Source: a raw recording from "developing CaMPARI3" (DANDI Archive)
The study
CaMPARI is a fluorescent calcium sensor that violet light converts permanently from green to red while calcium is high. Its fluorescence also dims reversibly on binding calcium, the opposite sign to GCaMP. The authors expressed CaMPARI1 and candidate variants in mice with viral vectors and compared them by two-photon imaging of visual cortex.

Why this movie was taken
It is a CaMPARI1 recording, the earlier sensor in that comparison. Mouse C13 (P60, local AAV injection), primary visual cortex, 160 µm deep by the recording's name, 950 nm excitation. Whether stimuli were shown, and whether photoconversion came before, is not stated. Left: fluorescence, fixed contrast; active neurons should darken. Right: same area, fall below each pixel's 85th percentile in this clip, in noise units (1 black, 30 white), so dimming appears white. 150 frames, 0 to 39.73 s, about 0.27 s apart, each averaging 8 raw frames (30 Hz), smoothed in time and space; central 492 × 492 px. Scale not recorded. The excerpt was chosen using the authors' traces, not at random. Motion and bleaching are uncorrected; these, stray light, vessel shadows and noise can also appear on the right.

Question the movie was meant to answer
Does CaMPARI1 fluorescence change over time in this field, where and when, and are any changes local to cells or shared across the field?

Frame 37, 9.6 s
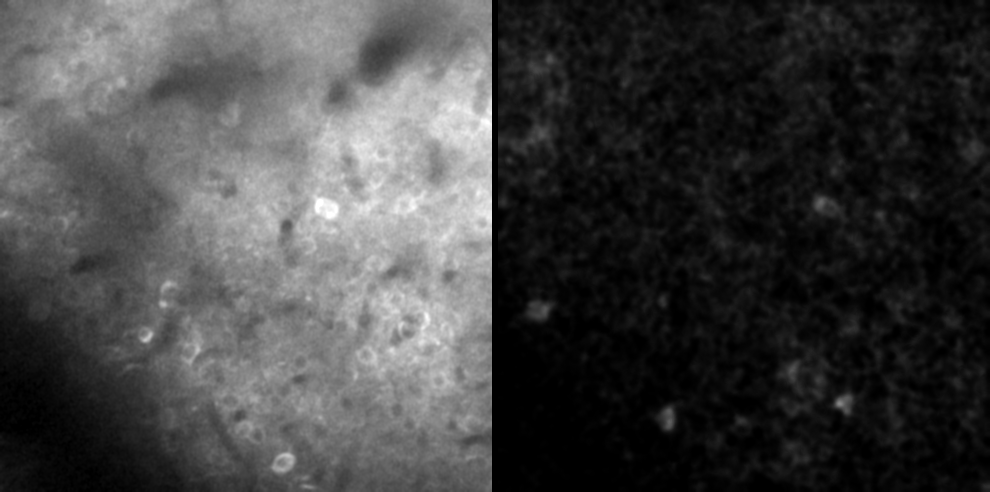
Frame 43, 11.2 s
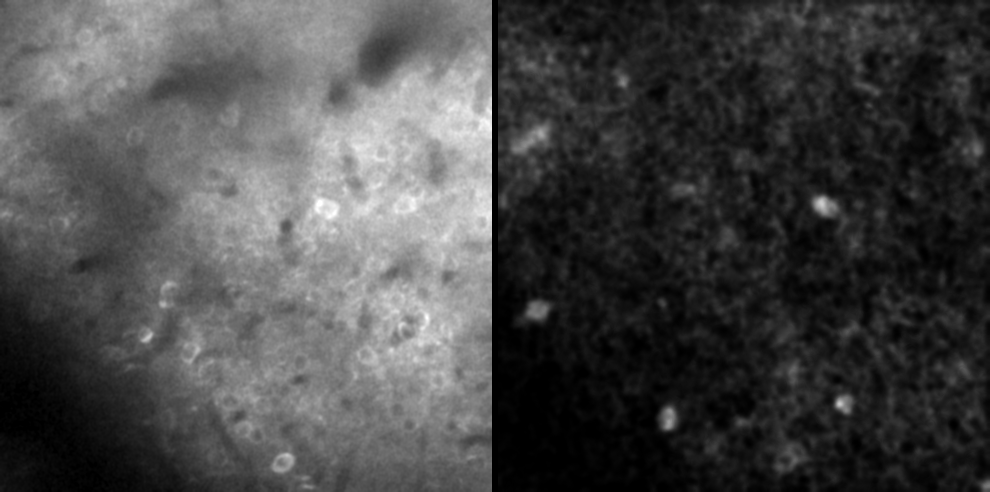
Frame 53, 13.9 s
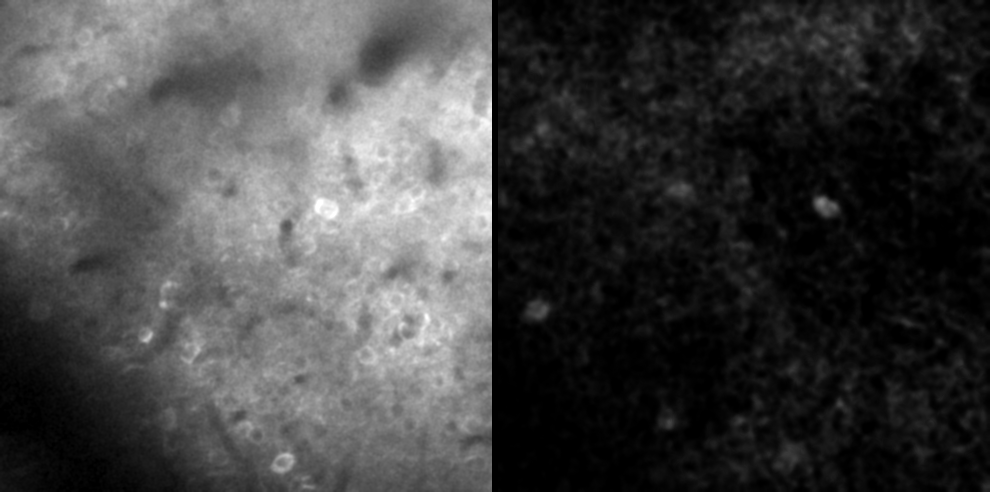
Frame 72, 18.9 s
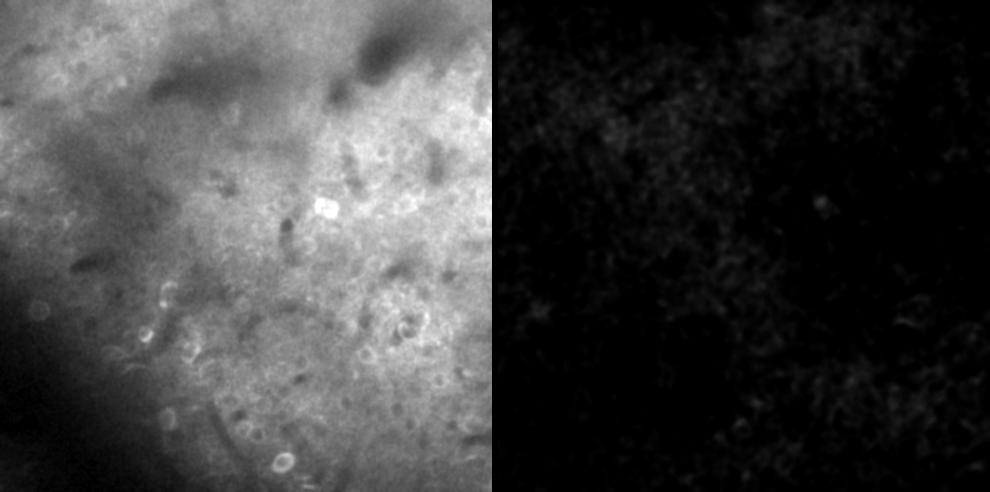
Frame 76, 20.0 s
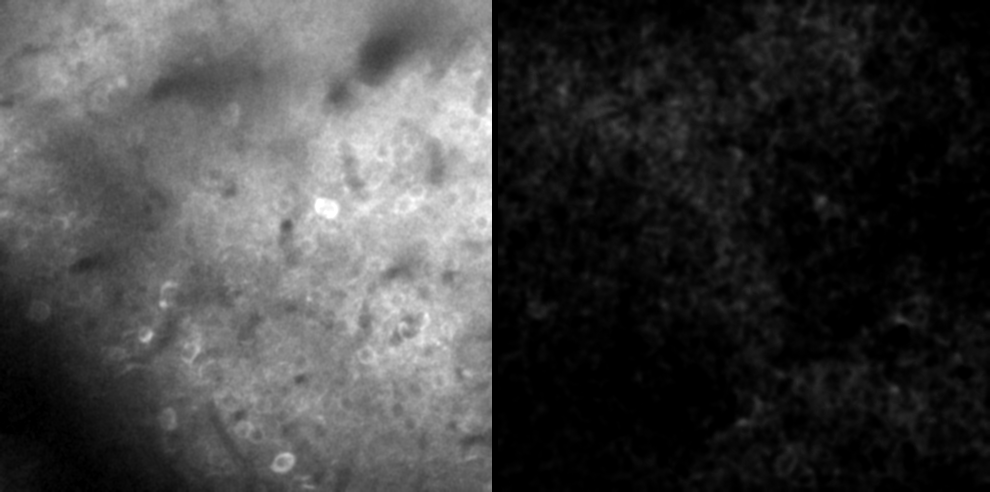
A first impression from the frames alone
Three field-wide dimmings on a 12 s clock, each with a different shape. The notes put the fastest falls at 8.7, 20.4 and 32.1 s, and the frames show the three dimming episodes. Their shapes differ. The first builds over about 4 s. The second falls within 2 s, holds a plateau and starts in the upper left and lower right. The third falls more gently. A fixed interval with a changing waveform fits a repeated external stimulus that varies in effectiveness, direction or behavioural state. A purely vascular response should have a more stereotyped waveform. Blood absorption could still supply part of the shared fall. The stimulus is inferred, not documented.

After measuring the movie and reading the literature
Visual cortex dims on a shared 12-second clock
The whole field of visual cortex dims at 8, 20 and 32 seconds, on the same 12-second clock as recordings from three other mice, most likely because an unrecorded visual pattern was shown for about 4 seconds in every 12, although blood flow or tissue movement could supply part of the dimming.

What could not be tested comes first: there is no stimulus log, no calcium-insensitive fluorophore and no unstimulated recording, so the stimulus and the calcium share of the dimming are inferred.

The cortex dims three times across the labelled field. The fastest falls are at 8.5, 20.3 and 32.0 s, with field-mean losses of 7.2, 5.8 and 3.7%. Recovery begins about 4 s after each onset. The shapes differ: the first ramps for 4 s, the second falls within 2 s and holds, the third is smaller. This is field-wide, and subregions agree better within an episode than between episodes. Yet it is ordinary: the same shape ratio spans 0.12 to 3.33 over 18 trials in six movies, and these three lie inside. The claim that the second fall starts in the upper left and lower right fails; half-fall times are equal and only amplitude varies.

Three events in one clip barely support a clock (p 0.045). The other movies do. In six recordings from four mice, 18 of 18 predicted trials dim and 17 of 18 rank in the steepest quarter of start times, though one is only -0.2%. Allowing one random phase per mouse, the three other mice match this one at p 0.0006, and clips from mid-recording alone give p 0.0026. The joint period is 12.0 s. One matching movie is documented as visually stimulated. Against strict locking, 11 of 31 strong falls lie off the clock, so spontaneous dimming is present too.

Published CaMPARI work with closely similar methods uses 4 s gratings and 8 s of gray, although this file's frame count does not fit the published 40 trials. Fourteen local spots dim beyond their surround; 10 pass threshold in one episode only, and none does at two control times. Changing grating direction would do this, but direction was not recorded and each episode is a single trial.

The shared dimming is probably mainly calcium, since neuropil responses to gratings are strong and coherent. But gratings also dim GFP through blood absorption, and vessel shadows here dim as much as neuropil. My vessel-area test failed its control and excludes nothing. A sub-pixel tissue shift tracks the dimming closely (r 0.94); applied alone it changes brightness by 0.12%, so lateral motion is not the cause, while axial motion stays open.

The finding is real but ordinary: a population response on a stimulus clock that was left out of the metadata, with its waveform differences unexplained.

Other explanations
1. Haemodynamic occlusion as main cause, 0.15; as a contributor, about 0.5. For: gratings dim GFP in V1 L2/3 (PMC12119086); vessel-shadow pixels dim as much as neuropil (-8.1 v -7.2, -6.5 v -5.5, -3.4 v -3.5% at 4 s); the fall is near multiplicative. Against: t50 0.53 s in 2 of 3 episodes (1.33 s in the first), faster than typical vascular dilation (established knowledge; smoothing limits it); spot-specific responses, which concern cells and not the shared fall. My vessel-area test does not count: it failed to detect a simulated 5% dilation in 4 of 4 vessels. The reader's argument that a vascular response would be more stereotyped is untested.
2. Movement or focus, 0.07. For: a real shift of about 0.6 px tracks dimming at zero lag (r 0.94; R2 0.99 on time and shift); gain-only simulation gives no shift; R2 is 0.74-0.85 in four other movies. Against: a pure 0.64 px shift changes mean F by -0.12%, blocks by at most -0.9%. Axial movement is open: sharpness is only an indirect check and falls slightly in the third episode (a check plot).
3. Spontaneous slow activity or bleaching as the source of the clock, below 0.02: it would not share phase across mice. Spontaneous activity does add off-clock falls.
4. Light leak or stimulus-locked gain change, below 0.03: leak would brighten; spots differ between episodes.

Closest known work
Nearest: PMC9871923 (opened), CaMPARI1 v CaMPARI2 in mouse V1 under light anaesthesia, 950 nm, 30 Hz, 512x512, gratings in 8 directions for 4 s then 4 or 8 s gray; negative direction-dependent somatic responses, with traces plotted per caption (figure not seen). Same: sensor, area, sign, trial length. What is left: the field-wide neuropil waveform per trial, not found in the passages read; an ordinary extension.
PMC10570384 (opened): 4 s grating, 8 s gray, CaMPARI2 photoconversion.
PMC5519560 (opened): grating-driven neuropil responses in V1 L2/3 with OGB/GCaMP6s, more reliable than somata, noise correlations coherent to at least 200 um. Differs: positive sensors.
PMC12119086 (opened): gratings dim GFP in V1, same sign without calcium.
PMC6202339 (opened): CaMPARI2 responses to 8-direction gratings in V1.

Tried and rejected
Lateral shift as cause (-0.12%); gain change faking the shift (0 px; 0.4 px control recovered as 0.38 and 0.36); 8 or 16 s period; upper-left and lower-right start; start-up decline as the clock (mid-recording clips keep it, p 0.0026); duplicated frames and saturation. Vessel dilation: measured but the control failed, so discarded.
RAW-DATA HANDLING: clips were chosen to include a clear local dip, so amplitudes may be high; but time is counted from raw frame 1 and selection used no clock, so it is unlikely to make a common phase. Smoothing and 8-frame averaging blur onsets by about 0.4 s (falls appear to start before 8 s) but cannot make 12 s periods. The 85th-percentile display exaggerates late dimming because bleaching is uncorrected; I measured the left panel.

